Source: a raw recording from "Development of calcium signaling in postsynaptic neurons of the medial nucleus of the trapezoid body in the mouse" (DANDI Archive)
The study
The authors image calcium in neurons of the medial nucleus of the trapezoid body (MNTB), an auditory brainstem relay in which each neuron is driven by a giant glutamatergic synapse, the calyx of Held. Slices come from mice aged one day to three weeks, spanning hearing onset at about day 12, and receive transmitter receptor agonists or trains of electrical stimuli.

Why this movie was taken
It is one of many recordings made to compare receptor-linked calcium signals across ages; it was not chosen for what it shows. Postnatal day 2 mouse, sex unknown. The caption says GABA and glycine were applied; the session name mentions only GABA. Drug times, doses and order are not stored. Widefield GCaMP fluorescence, brighter when calcium rises. Left: fluorescence, not corrected for bleaching. Right: dF/F against the first 40 s, roughly corrected for bleaching (dark grey no change, black -6.6%, white +19.9%). 199 frames, about 3 s apart, 0 to 594.9 s; pixels binned 2x2; scale not recorded. Motion is uncorrected: paired light and dark edges suggest tissue movement, slowly darkening cells may be bleaching, and bands or uniform shifts may be optical.

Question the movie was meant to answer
Does calcium in MNTB neurons of this age change during application of GABA and glycine, and if so when, in which cells and in which direction?

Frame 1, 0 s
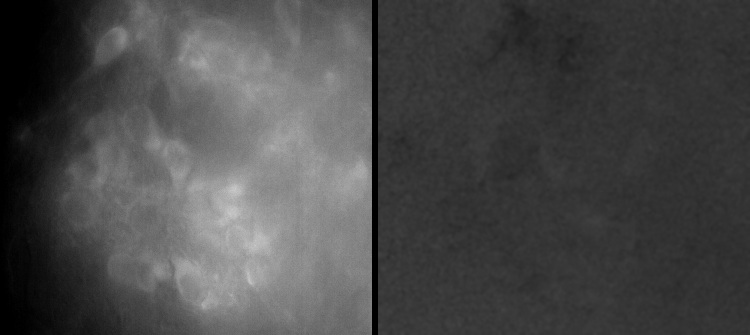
The tissue is a slice of newborn MNTB in which packed, rounded neuronal cell bodies express GCaMP. Several appear as bright rims around dimmer centres, as expected if the sensor fills the cytoplasm and is largely kept out of the nucleus. Between them lies a haze, probably neuropil and out-of-focus cells.

In the mature circuit, each principal neuron is driven by one calyx of Held and sends glycinergic inhibition to other auditory nuclei. At postnatal day 2, about ten days before hearing, calyces are only beginning to form. The neurons also receive GABA and glycine, whose receptors open chloride channels. In many immature neurons, NKCC1 loads chloride into the cell while KCC2 extrusion is weak, so opening these channels lets chloride leave and depolarises the membrane. That could open voltage-gated calcium channels and raise GCaMP fluorescence. If chloride is already low, or shunting dominates, calcium should stay flat or fall. The drugs test which holds here.

For now the neurons look near rest: dF/F is almost uniform, with no bright soma. Faint dark patches, near the upper cell group and among the central cells, mean slightly less signal than the 40 s average, from small calcium differences or slight tissue shift. Raw brightness alone cannot rank resting calcium, since expression and depth also vary.

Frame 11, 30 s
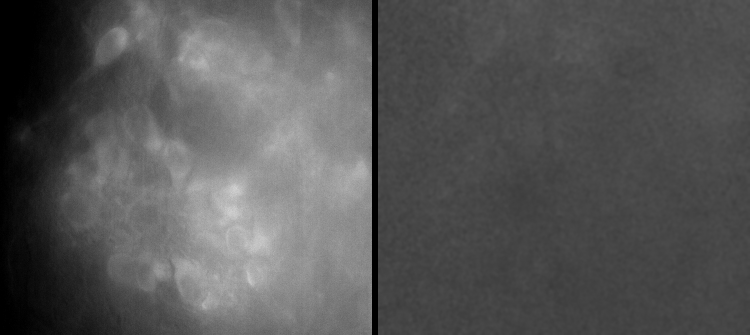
The MNTB neurons stay close to rest through this half minute, with no steep or isolated calcium rise, but the tissue is not quite steady. Signal climbs from the first frame, by about 2% across the slice and by 3 to 4% in the upper cell group, which starts slightly below its average and ends about 2% above it. That uneven gain could be slow calcium entry in those cells and their neuropil, or a small optical drift.

Cell-poor areas rise too, so most of the change is shared. Outlines barely move or blur meanwhile, which makes tissue displacement a poor explanation, but slow changes in illumination or diffuse neuropil calcium remain possible. Neurons depolarised through chloride channels might later stand out as individual somata. Because drug timing is unknown, this quiet does not show that GABA or glycine is ineffective; it gives a low-activity reference, taken while the signal was already creeping upward.

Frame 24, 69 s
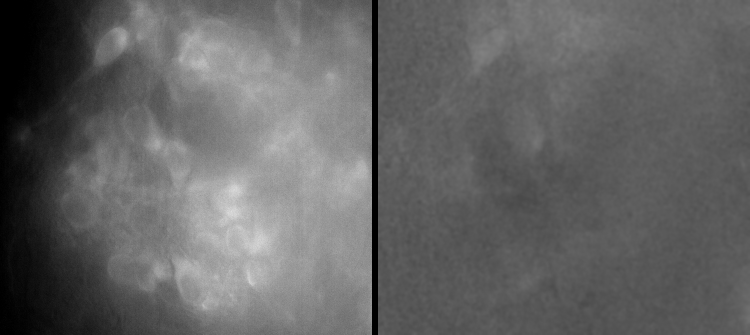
One neuron, the isolated soma at the upper left, now separates from its neighbours, perhaps the first sign of a calcium rise. Its whole cell body, including the tapered end, brightens gradually from about 36 s and reaches nearly 6% at 69 s, against about 4% in the tissue just around it and 3% across the slice. The upper cell group rises with it more diffusely, to about 5%, and by 69 s a soma-sized patch at the top edge of the central cluster follows. Cells deeper in that cluster lag, at 2 to 2.5%.

A slow rise staggered between cells would fit agonist washing in and chloride efflux mildly depolarising some neurons, with modest calcium entry. That is a guess, because drug timing is unknown. The field-wide part of the rise is present in the uncorrected fluorescence, so bleach correction did not create it; slow illumination drift or neuropil calcium could. No neuron shows a steep calcium transient, so a GABA or glycine response is not established.

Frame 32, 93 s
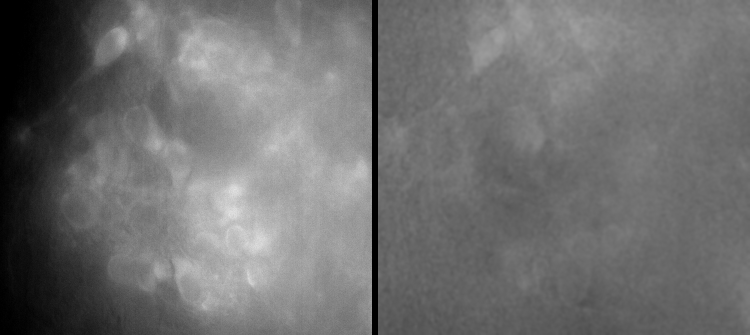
The upper-left neuron keeps gaining signal, but mostly along with the tissue around it, so evidence for its own slow calcium rise grows only a little. Its whole soma climbs from nearly 6% to between 8 and 9% by 93 s, while nearby tissue reaches between 6 and 7% and the slice as a whole 5%; its lead is about 2%. The upper cell group rises alongside it, to 7 or 8%. The patch at the top of the central cluster fills out into a soma-sized area, and from about 78 s another appears just below the upper group, where the raw fluorescence shows no sharp cell, so it is probably an out-of-focus neuron. Cells deeper in the central cluster still lag, near 4%.

A gradual gain without sharp transients would fit weak, sustained depolarisation and modest calcium entry, perhaps through chloride efflux, but resting drift in calcium or a slow optical change could look similar. No neuron falls below its starting level.

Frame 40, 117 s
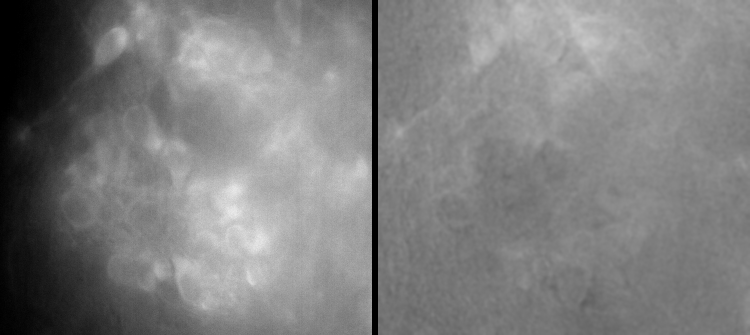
Signal now rises across almost the whole slice instead of in chosen neurons, so a response confined to a few cells looks weaker than I suggested at 93 s. The slice climbs from 5% to between 7 and 8% by 117 s. The upper-left neuron gains slightly less than its immediate surroundings, and its lead narrows to below 2%. The upper cell group gains most, reaching about 11%, but diffusely and along a straight oblique edge that outlines no soma. Central-cluster neurons share the lift, at 6 to 7%.

At 117 s the thin process running from the upper-left neuron toward a small spot at the slice's dim side stands out, as do rims of some cluster cells. Outlines appearing together in separate cells fit the small jolt of the slice in this frame better than calcium rising in each. The shared climb is different: it is present in uncorrected fluorescence, so it is not bleach overcorrection. Diffuse calcium entry in neurons and neuropil under chloride-driven depolarisation could produce it, as could a slow illumination change. No neuron shows a sharp transient.

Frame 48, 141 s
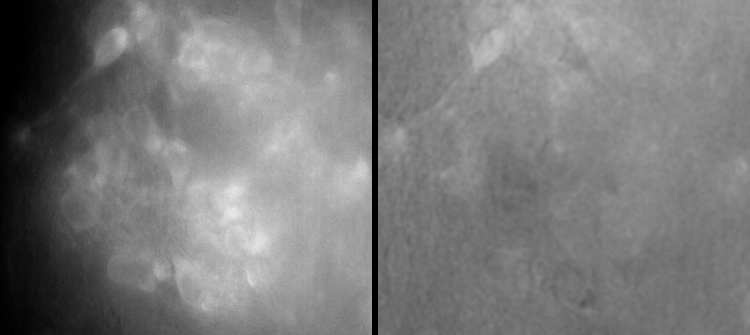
The field-wide rise levels off and then starts to reverse, which suggests a change of state in much of the tissue. Slice signal holds near 8 to 8.5% from about 126 to 138 s, while the upper-left neuron continues up to about 13% and a soma at the right edge also gains a little. Those late, local gains support a slow calcium rise in these two cells. The process running from the upper-left neuron's tapered end stays visible, and the spot at its far end broadens.

At 141 s signal drops by between 1 and 2% across the slice in one 3 s step. The loss is not equal: the central core, lower soma and upper group lose about 2 to 2.5%, and the spot about 1%. A lamp flicker alone should dim them in proportion, so falling calcium in some cells may contribute, though one step is too little to tell. If GABA or glycine is arriving, shunting could reduce calcium entry; fading of an earlier drug effect would look alike.

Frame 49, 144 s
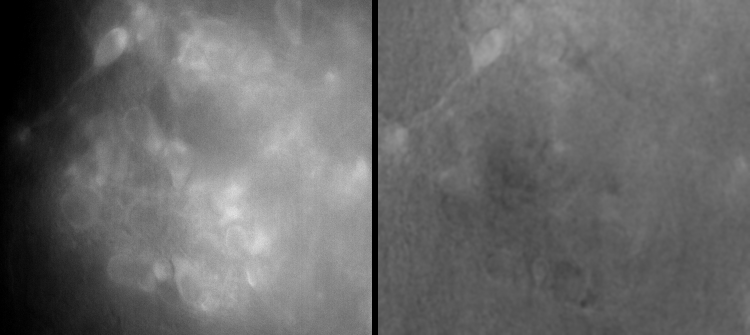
Signal falls a second time, and faster, so the drop at 141 s is the start of a sustained decline and not a one-frame flicker. Across the slice it loses almost 3% in this 3 s step, from about 7% to 4%. The central core and lower soma lose 3 to 3.5%, down to about 2%, and the upper group nearly 4%, while the spot at the end of the long process loses less than 2%. None is below its starting level yet.

A loss that differs between cells and continues from step to step is better explained by calcium falling in many neurons and the neuropil, with some somata losing more, than by illumination alone. Reduced calcium entry through shunting or hyperpolarisation by opened chloride channels is one possible cause. Acidification, which can follow bicarbonate leaving through GABA receptors (PMC3807543), might also dim GCaMP without any calcium change.

The upper-left neuron falls with the tissue but keeps its lead of 2 to 3%, as do its process and the spot.

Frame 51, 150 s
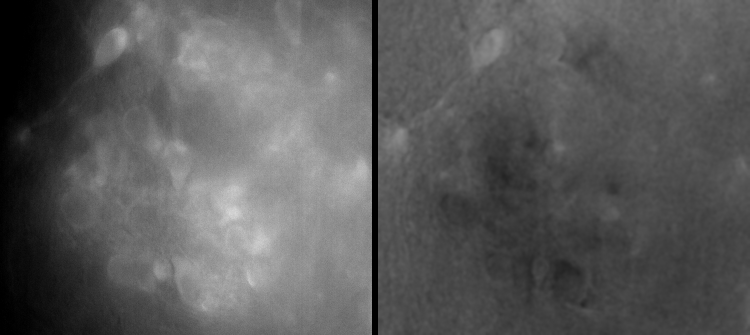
Some MNTB neurons now lose clearly more signal than the tissue around them, so a cell-specific fall in calcium is the likeliest reading. The decline slows with each step, and the slice reaches about 2% at 150 s. The central core falls from about 2% to just below its starting level, the lower soma to 1 or 2% below, and rounded somata at the cluster's outer edge and lower end darken too, along with a cell in the upper group. Cells beside them, including the tapered central neuron, stay above baseline.

The dark areas fit whole cell bodies. The slice hardly moves, and fine and coarse detail lose contrast together, so defocus and displacement explain this poorly. If GABA or glycine is arriving, chloride conductance could shunt or hyperpolarise these cells and reduce resting calcium entry; loss of a depolarising drug effect or GCaMP dimming by acidification could look the same. The upper-left neuron dims to about 6% but stays above its surroundings, so cells differ.

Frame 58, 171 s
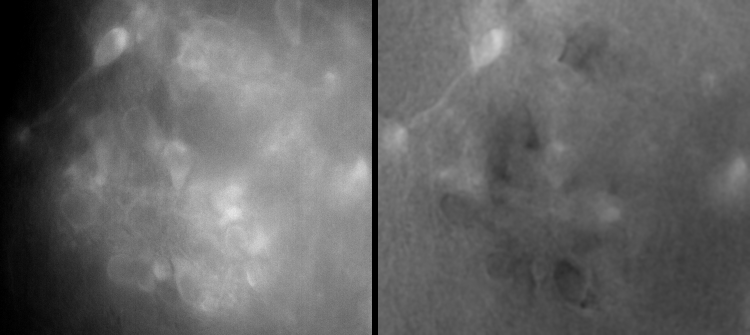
The decline bottoms out near 153 s and reverses, with neurons recovering at different rates. The slice reaches about 1%, with the core, lower soma and outer-edge neuron 1 to 2% below their starting level, and then climbs past 3% by 171 s. Leading the climb, the upper-left soma goes from 6% to nearly 12%, and its lead over nearby tissue grows from about 3 to 5%; its process stays visible to the spot at the far end. A soma at the right edge rises from 2% to about 6%, and patches in the outer central cluster follow, while tissue beside the lower right gains only about 1%.

Depolarisation by chloride efflux, opening voltage-gated calcium channels, could produce such slow, unequal rises, but drug timing is unknown.

The dipped cells lag: the core is only 1 or 2% above its start by 171 s and the lower soma still just below it. A fall and return over tens of seconds fits a reversible drop in calcium, so brevity is no argument against a drug action.

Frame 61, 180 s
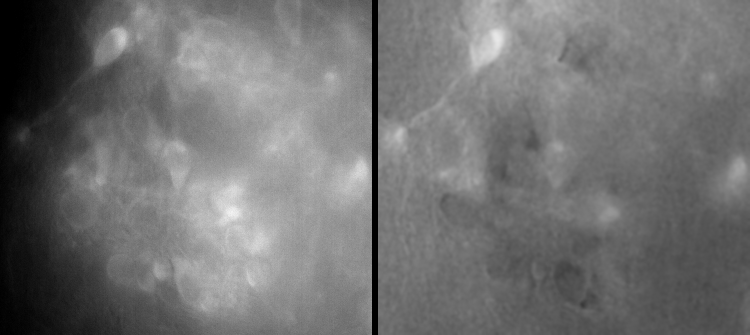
The MNTB neurons continue a broad recovery: cells that rose early go on climbing, and the cells that had dipped now climb at least as fast. Over 9 s the slice gains about 2%, the upper-left soma goes from nearly 12% to 14%, and the right-edge soma from 6% to 8%, so neither is yet on a plateau. The central core rises from 1 or 2% to about 4%, leaving two small dark wedges, and the lower soma crosses back above its starting level.

In the outer cluster, a soma-sized patch beside the core fills out by 174 s and keeps gaining, and the tapered central neuron shows its whole outline.

Return of the same somata that fell supports a real, reversible cell signal, because drift would not be expected to undo itself cell by cell. Calcium entry resuming as inhibition wanes, or depolarisation through chloride efflux, could drive it; recovery from acidification would raise GCaMP fluorescence as well. Without drug times these cannot be separated.

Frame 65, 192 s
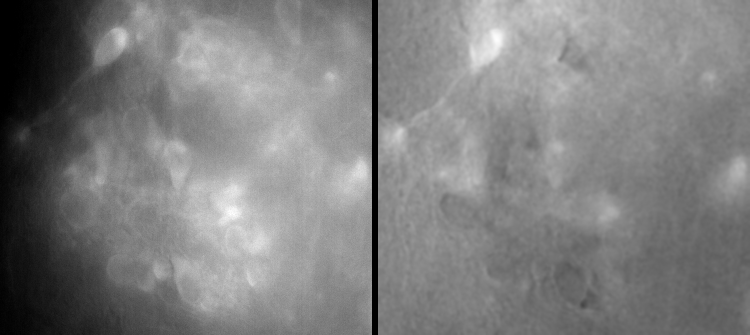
The MNTB neurons are still gaining signal together, and the cells that had dipped now rise fastest, so the recovery has spread from the leading cells to the rest. The slice climbs from about 5% to 7 or 8%. The upper-left soma reaches 16%, so it has not plateaued, and the right-edge soma about 10%; both gain about as much as their surroundings and their leads stop growing. The process and the spot at its far end stay visible.

The central core gains between 2 and 3%, to nearly 7%, and the dimmed cell in the upper group gains almost 4%. The two dark wedges in the core fade, and the lower soma reaches about 4%. None of these areas now sits below its starting level, so the fall seen at 150 s was transient, not lasting.

A shared climb with different starting times would fit calcium returning and then rising past rest in many neurons and the neuropil. A slow illumination change could add to it but would not favour the cells that had fallen.

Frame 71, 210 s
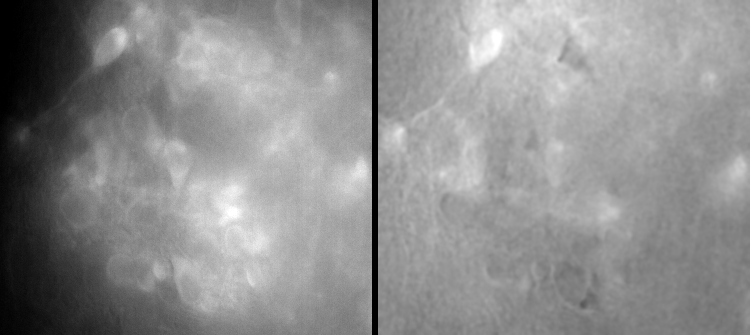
The rise becomes almost general: slice signal passes its level at 138 s and reaches about 10% by 210 s, now faster in the cells that had dipped than in the early risers. The central core and the dimmed cell of the upper group gain 3 to 4%, the slice between 2 and 3%, and the upper-left soma between 1 and 2%, to nearly 18%. The upper-left and right-edge somata are therefore approaching a ceiling, and the upper-left soma loses some lead. Slowing entry, or extrusion catching up with it, could cause that.

The lower soma reaches about 6%, still dim beside its neighbours but well above its start. The climb is present in uncorrected fluorescence, so bleach correction does not explain it. Diffuse calcium in neuropil and out-of-focus neurons probably supplies much of it, with illumination drift a rival for the shared part. The sharp dark notch in the upper group persists with a bright edge, so part of it more likely marks displaced tissue than calcium lowered by GABA or glycine.

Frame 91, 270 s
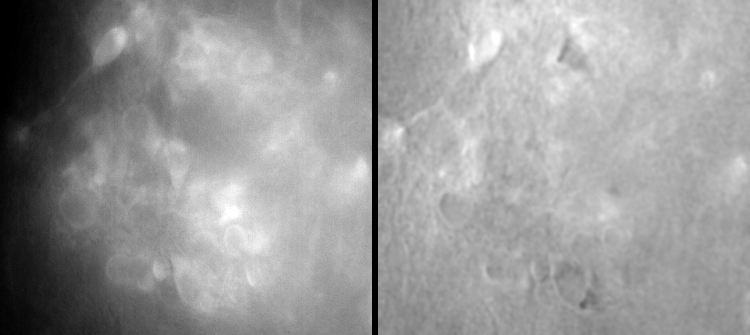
The broad rise crests and begins to turn, making this second rise larger than the first. The slice peaks near 12% at about 245 to 255 s, the upper-left soma near 18% at about 240 s, and the core near 12%, so the neurons that had dipped end up as high above their start as the tissue around them. The lower soma peaks near 9%, so it still lags. Calcium entry matched by extrusion would give such a crest, but drug timing is unknown.

The leads of early risers shrink: the upper-left soma's falls from 4 or 5% at 210 s to about 3%, and the right-edge soma's declines slightly. Their tapered or outer parts fade first, while one edge of the upper-left soma stays bright.

The slice also creeps sideways during this interval, most around the upper-left neuron, and crisp paired edges appear there, at the lower soma and around a rounded neuron at the cluster's outer edge. Those thin rims are better read as displacement than as calcium; the broad crest, shared by whole somata, is not explained by it.

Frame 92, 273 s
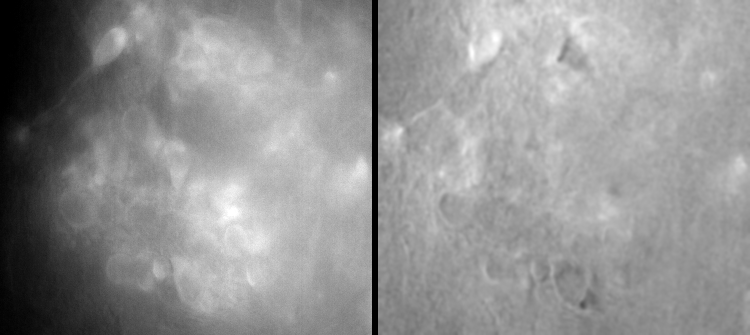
The MNTB neurons show no new cell-specific calcium change in this 3 s step. Signal drops by about 1% across the whole slice, cell-poor tissue included, and by almost the same amount in every soma. Neurons responding to GABA or glycine would be expected to differ in timing and size, so a small illumination change is likelier. It differs from the decline that began at 141 s, which continued for several steps and took more from some somata than from others.

The upper-left soma dims with the tissue but keeps its lead of about 3%, as do the spot at the end of its process and the right-edge soma, so whatever calcium elevation they hold has not collapsed. The rounded neuron at the cluster's outer edge and the lower soma look darker only because of the shared drop. Their contrast with neighbouring tissue barely changes, which gives no support for a drug-driven fall in calcium here.

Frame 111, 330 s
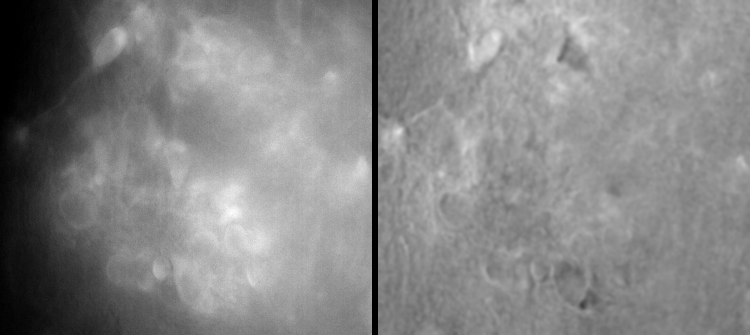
The slice begins a slow decline from its crest, which fits raised calcium decaying in many cells, with no new response starting. Tissue signal recovers from the brief dip to between 11 and 12% by 288 s, then sinks to about 9% by 330 s, cell-poor areas included. The central core falls about as much as its surroundings and remains 8 to 9% above its start.

Beyond that shared fall, the right-edge soma contracts to a small spot and its lead drops from about 3 to 2%, and the outer-cluster patch fades toward its surroundings. The upper-left soma dims to 13%, with a lead of 2 to 3%, leaving a brighter rim around a greyer interior. Calcium extrusion as a drug washes out or its receptors desensitise could do this. The bright rim also fits the small sideways displacement of this cell.

The lower soma and outer-edge neuron stay dim beside their rims, but none is below its starting level, so GABA or glycine lowering calcium gains no support in this interval.

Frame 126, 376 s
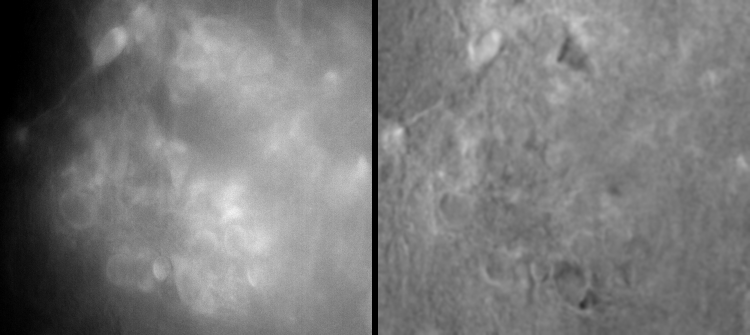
The MNTB neurons show no new calcium response, and the early risers now fall in step with the tissue, so little of their decline needs a cell-specific cause. Signal sinks by about 2% across the slice in small, uneven steps, to between 6 and 7%, cell-poor lower right included. Because the whole slice had risen and is now returning, slow decay of a shared calcium elevation is the simplest reading, with some bleaching probably added and optical drift still possible.

The upper-left soma, now at 11%, keeps a lead of about 3%, as does the spot at the far end of its process, while the right-edge soma persists as a small spot. Calcium may therefore still be modestly raised in these cells, although the upper-left soma's bright flank and greyer interior also fit its sideways displacement.

The central core and lower soma darken with their surroundings and their contrast changes little. Both remain above their starting level, at about 7 and 4%, so inhibition of resting calcium entry by GABA or glycine gains no support here.

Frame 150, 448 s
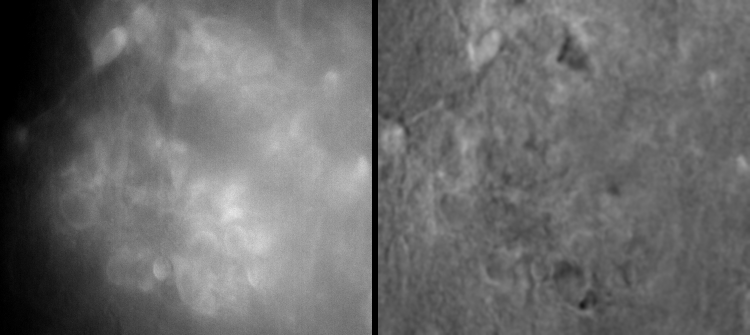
The MNTB neurons show no new calcium response; they keep sinking together with the tissue around them, so nothing here requires GABA or glycine to act on particular cells. Signal falls by about 2%, to just above 4%, a little faster after 436 s, and cell-poor areas fall as well. This continues the return of the shared elevation; calcium decay, bleaching and optical drift cannot be told apart.

The upper-left soma drops slightly more than the tissue, to about 8%, and its process and the spot at the far end dim but stay visible. Its lead is between 2 and 3%, about half its greatest value near 180 s. A modest calcium elevation may be decaying slowly in this cell, but a lasting displacement of 1 pixel or less keeps one flank bright and is a rival explanation for what remains.

The core is still about 4% above its start and the lower soma about 2%. A small dark wedge at the lower soma's edge lies below baseline, but its paired bright edge suggests tissue movement more than lowered calcium.

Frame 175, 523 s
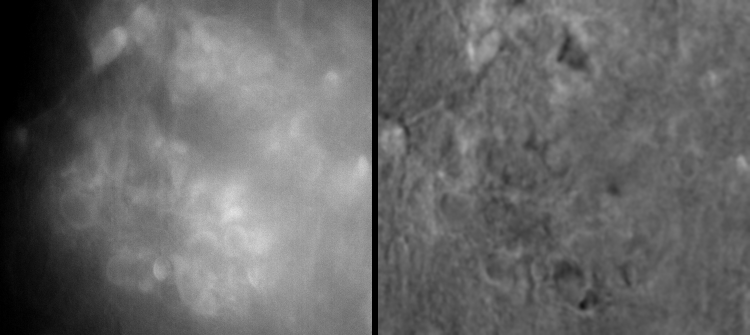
The MNTB neurons stay nearly steady, with no new calcium response in either direction. Tissue signal sinks by less than a percent over 75 s, to nearly 4%, cell-poor areas included, so the slow shared decline has almost levelled; calcium decay, bleaching and optical drift could all contribute.

The central core falls slightly more, by about a percent, but still lies 2 to 3% above its starting level, and the lower soma about 1% above. Resting calcium could be declining a little faster in these cells, but the difference is too small and diffuse to credit to GABA or glycine.

The upper-left soma dims to about 7% and its lead shrinks to about 2%, while its process and the spot at the far end remain faintly visible. A slowly shrinking lead is what cells extruding calcium would show, but the fixed dark edge beside the bright flank shows that displaced tissue accounts for some of the remaining pattern. A small persistent elevation in that neuron remains possible.

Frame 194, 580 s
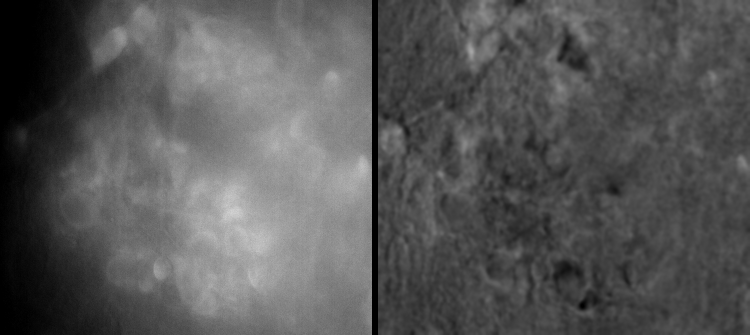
The MNTB neurons show no new cell-specific response; they dim together with the tissue around them, so GABA or glycine need not be acting here. Signal falls by between 2 and 3% in uneven steps, slowly until about 553 s and most clearly by 580 s, in cell-poor areas too, leaving the slice only about 1% above its start. Steps this shared are probably partly optical, added to the slow decay and bleaching.

The central core now lies about at its starting level, with patches up to 1 or 2% below, the first dip there since the one near 150 s. Its contrast with neighbouring tissue grows only slightly, so lower resting calcium is possible, but a shared fall added to its old lag explains most of it. The lower soma, between 1 and 2% below its start, behaves similarly.

The upper-left soma's lead has shrunk to between 1 and 2%, and its process and the spot at the far end are fainter. Most of its extra signal has therefore faded over several minutes, as a decaying calcium elevation would; the thin bright flank that remains fits displaced tissue.

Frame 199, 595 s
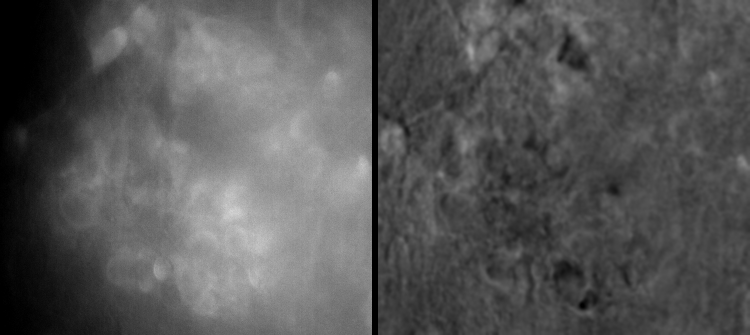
The MNTB neurons end the recording without a new calcium response. Over these 15 s tissue signal hardly changes, and the pattern among cells stays fixed. The slice is back within about 1% of its start, the central core is at its starting level with patches a percent or two below, and the upper-left soma leads its surroundings by only 1 or 2%. The lower soma's upper part lies about 3% below its start, but this deficit is a crescent, not the whole cell, so displacement explains much of it.

Across the movie, the clearest event is the fall from 138 to 153 s and the recovery that followed. Rounded somata in the core, lower cluster and upper group lost more signal than their neighbours, then regained it, while the upper-left and right-edge neurons led the second rise. Calcium probably fell and returned in those cells. Shunting or hyperpolarisation through chloride channels could cause the fall and chloride-driven depolarisation the rises, but acidification and an optical share are not excluded. Without drug times, neither can be assigned to GABA or glycine.

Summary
At postnatal day 2, MNTB neurons receive both GABA and glycine; GABA's share shrinks with age (PMC4114201). In many immature neurons chloride efflux depolarises the membrane and GABA raises calcium (PMC3807543); low internal chloride would favour inhibition instead. GCaMP reports only the outcome.

Signal rose, fell, rose again and decayed across the slice, in the uncorrected fluorescence too. It climbed from the start to between 8 and 9% at 138 s, strongest in the upper group and upper-left neuron. Within 15 s it fell to about 1%. Rounded somata in the core, lower cluster and upper group lost most, several dropping 1 or 2% below their start. From about 156 s it recovered, led by the upper-left soma and followed by a right-edge soma and outer-cluster patches, and then by the cells that had dipped. The slice peaked near 12% and the upper-left soma near 18% at 240 to 255 s. Everything then declined to within about 1% of the start by 595 s, when the upper-left cell's lead had shrunk from 5 or 6% to 1 or 2%. Displacement stayed around a pixel or less but left paired edges late in the movie.

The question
The movie answers this partly. Calcium probably fell in a set of neurons between 138 and 153 s and came back over the next minute. The fall and recovery trace the same cell bodies, fine and coarse detail dim together, and a shared flicker at 273 s leaves no cell outline, so focus and lamp changes explain this part poorly. Calcium probably rose in the upper-left and right-edge somata ahead of the rest after 156 s. The shared rises, between 8 and 12%, may be calcium in many neurons and neuropil, but a slow illumination change is not excluded for them. The movie cannot attribute any of this to GABA or glycine: drug times are missing, and five other recordings with these drugs at days 2 to 3, one from the same animal, show no such double rise. Compare 138, 153 and 240 s.

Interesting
1. A fall between two rises could be drug arrival shunting active cells, or a depolarising effect ending and then returning. I am fairly sure of the cell pattern, unsure of the cause. Timed puffs, gabazine and strychnine, and gramicidin perforated-patch recordings would separate these.

2. Bicarbonate leaving through GABA receptors can acidify neurons (PMC3807543), which may dim GCaMP without a calcium change. Confidence is low. A pH sensor or a calcium-insensitive GFP in the same neurons, with bicarbonate-free solution, would test it.

3. Core and lower-cluster somata dipped, while the upper-left neuron, its process and the spot at its far end dipped less and recovered first. They may differ in chloride, maturity or cell type, or meet the drug at different times. I am moderately sure of the difference and unsure that the process joins the spot. Dye filling with two-photon imaging, and bumetanide to block NKCC1, would help.

